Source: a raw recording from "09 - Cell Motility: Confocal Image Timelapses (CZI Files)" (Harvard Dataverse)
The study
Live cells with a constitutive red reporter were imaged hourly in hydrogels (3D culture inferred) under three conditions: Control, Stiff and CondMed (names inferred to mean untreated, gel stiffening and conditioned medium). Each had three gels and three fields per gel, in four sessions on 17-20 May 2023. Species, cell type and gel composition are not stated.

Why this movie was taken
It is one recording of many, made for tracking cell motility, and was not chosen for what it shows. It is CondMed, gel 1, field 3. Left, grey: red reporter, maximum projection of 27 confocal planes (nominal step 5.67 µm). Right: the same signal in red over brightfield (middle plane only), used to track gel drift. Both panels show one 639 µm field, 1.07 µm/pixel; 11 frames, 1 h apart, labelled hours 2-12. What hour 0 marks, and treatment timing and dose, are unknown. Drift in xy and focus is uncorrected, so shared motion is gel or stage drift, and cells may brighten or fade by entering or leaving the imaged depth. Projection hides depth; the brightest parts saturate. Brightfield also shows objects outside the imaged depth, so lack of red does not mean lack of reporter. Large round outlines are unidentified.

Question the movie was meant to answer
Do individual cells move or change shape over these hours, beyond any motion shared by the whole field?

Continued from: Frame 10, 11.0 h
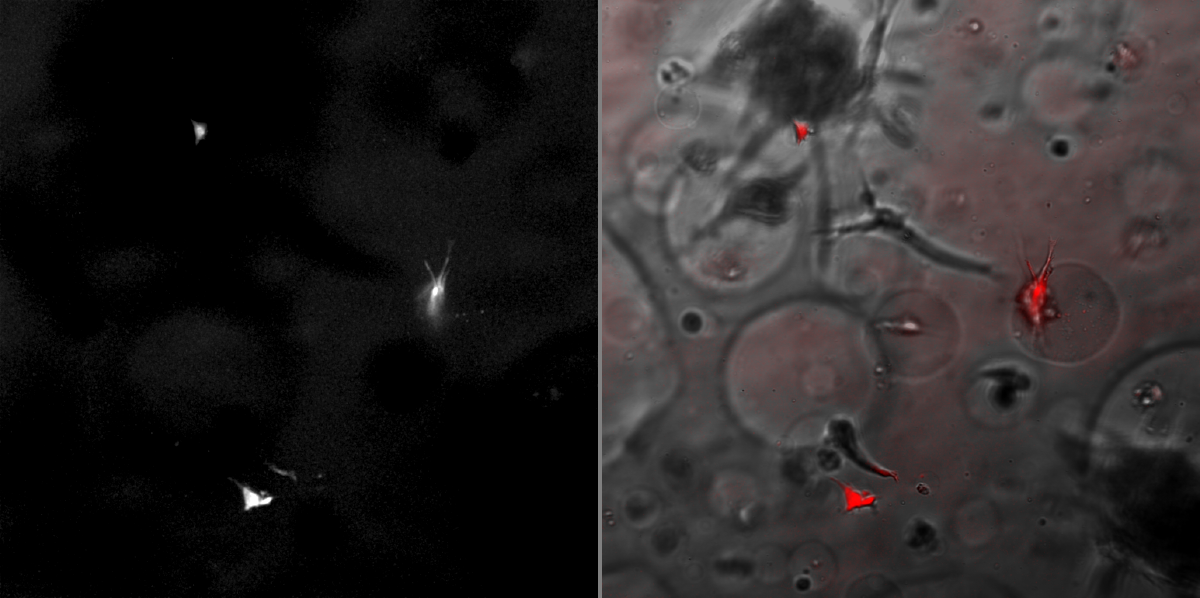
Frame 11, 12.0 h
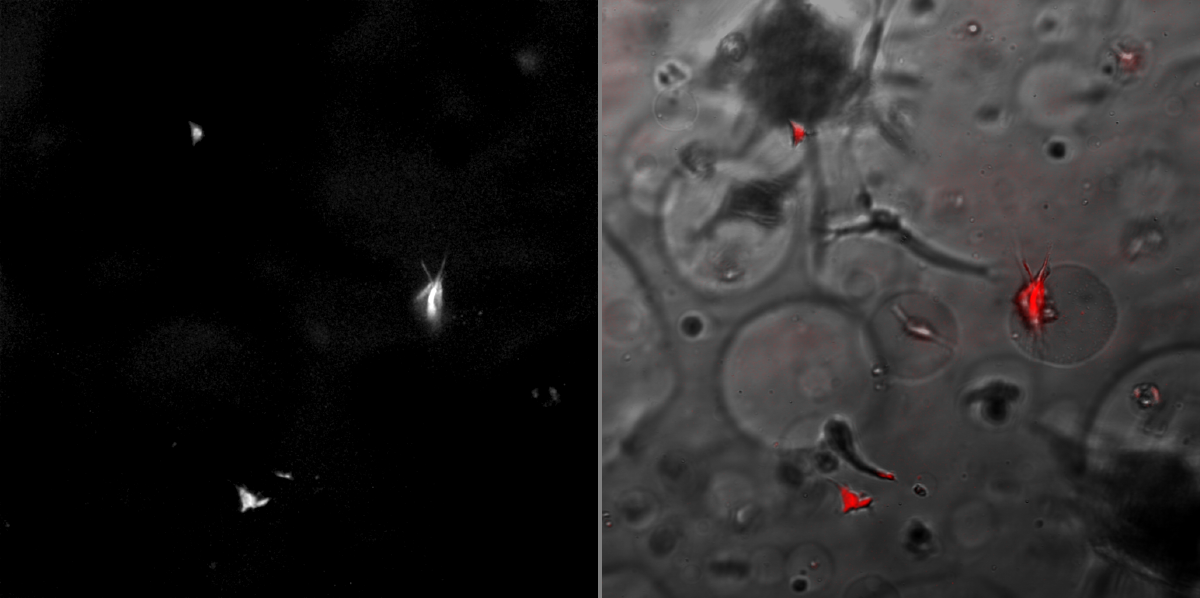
The small star-shaped cell leaves the pocket edge it approached last hour, so sustained hauling toward that wall now looks less likely. Its body moves back about 15-20 µm beyond the roughly 3-5 µm shared drift, and its tail swings from sideways to diagonal, ending short of the edge. It now looks like a spindle with two opposite ends. It may have released its grip and repolarized, but turning in a loose pocket fits as well. A faint reporter signal at its position suggests it carries the reporter.

The spiky cell's long thread ends about 10 µm nearer its body for a third hour, while its two prongs persist. That consistency strengthens actomyosin-driven retraction, although the brighter body and clearer side process mean changing depth still contributes. The small triangular cell under the upper aggregate shows a thin side process of about 15 µm in brightfield, longer than before.

The central, spindle and angular cells hold their places as the spindle's labelled tip shortens. The right-hand cluster keeps its flat arm and shifts some 14 µm within its pocket. Across hours 2-12, cells inside pockets move most. No reporter-positive cell persistently migrates through the gel, but the upper aggregate's process lengthens by roughly 100 µm and dark upper-right cells change place.

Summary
The movie shows scattered cells, probably in a 3D gel. Fibroblasts in degradable synthetic gels move by elongating, attaching, shifting the body and releasing the rear (PMC3857815), and mesenchymal cells often must clear a path (PMC6158345). Here most reporter-positive cells do not complete such a cycle. The polarized central cell keeps its fork and long process in brightfield from 2 to 12 h, and the bent spindle cell also stays in place, so both are probably anchored. The angular cell remodels its edge and thickens a side lobe at 7-8 h without travelling.

The active cells are mostly in brightfield. The small star-shaped cell shuttles inside its pocket from 5 h onward, by 12-36 µm each hour, changing between curved, star and spindle forms. The right-hand cluster swings and rearranges in its pocket, then spreads a flat arm at 11-12 h. A thick process from the large upper aggregate, nearly static until 6 h, reaches about 100 µm farther by 11 h. Dark cells at the upper right elongate and change place from 5 to 10 h.

The reporter fades from the central, round and spindle cells as it appears in the spiky and triangular cells. The fading cells soften in brightfield while the appearing spiky and angular cells sharpen, so the imaged depth is probably shifting; general bleaching or altered expression fits less well.

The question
Yes, for some cells. Shared drift totals about 37 µm over ten hours. Beyond it, the star-shaped cell covers roughly 210 µm between 4 and 12 h but ends only about 30 µm from where it began: fast movement without persistence. A neighbouring field of the same gel holds another pocket cell that rounds, moves and re-extends, which supports active motility over passive tumbling. The right-hand cluster moves about 8-15 µm in several hours. The spiky cell's thread lengthens about 15 µm at 9 h and then shortens by roughly 40 µm to 12 h, a likely retraction that tilt could mimic. The central, spindle, angular and compact round cells show no clear net migration. The aggregate's process and the upper-right cells suggest movement through gel itself, but they are defocused and the identity of the latter is uncertain between hours. Hourly sampling could miss brief protrusions. In two control fields the main reporter-positive cells also largely kept their places, but these few fields cannot show whether conditioned medium matters.

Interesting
1. The pocket cell is the most motile cell seen, yet goes nowhere. The pocket may free it from the mesh and leave only the wall to grip, so that it repeatedly attaches, pulls and releases. I am confident of the movement and unsure of the grip. Label the gel and actin, add tracer beads, and image every few minutes.

2. The upper aggregate's process advances at about 20 µm per hour between 6 and 11 h, its darkest part moving outward. It may be collective outgrowth or cells leaving along a track. Confidence is moderate, because a tilted process entering focus could add length. Take z-stacks through it with a nuclear label and test protease and myosin inhibitors.

3. The spiky cell sits at a pocket's edge with its prongs pointing into the gel, and its thread extends and then shortens while they persist. It may be probing and pulling on the matrix at a boundary. I am moderately confident of the length change, less of traction. Track it in 3D and measure bead displacement.

4. The central cell loses reporter first from its long process and then from its fork, and the spindle cell from its broad end toward its tip. Brightfield sharpness declines along the same direction in the central cell and stays best at the spindle's tip. Tilted cells leaving the imaged depth are likeliest, although brightfield nominally samples the middle plane; leakage from stressed cells is not excluded. Check the raw z-stacks and add a viability dye.

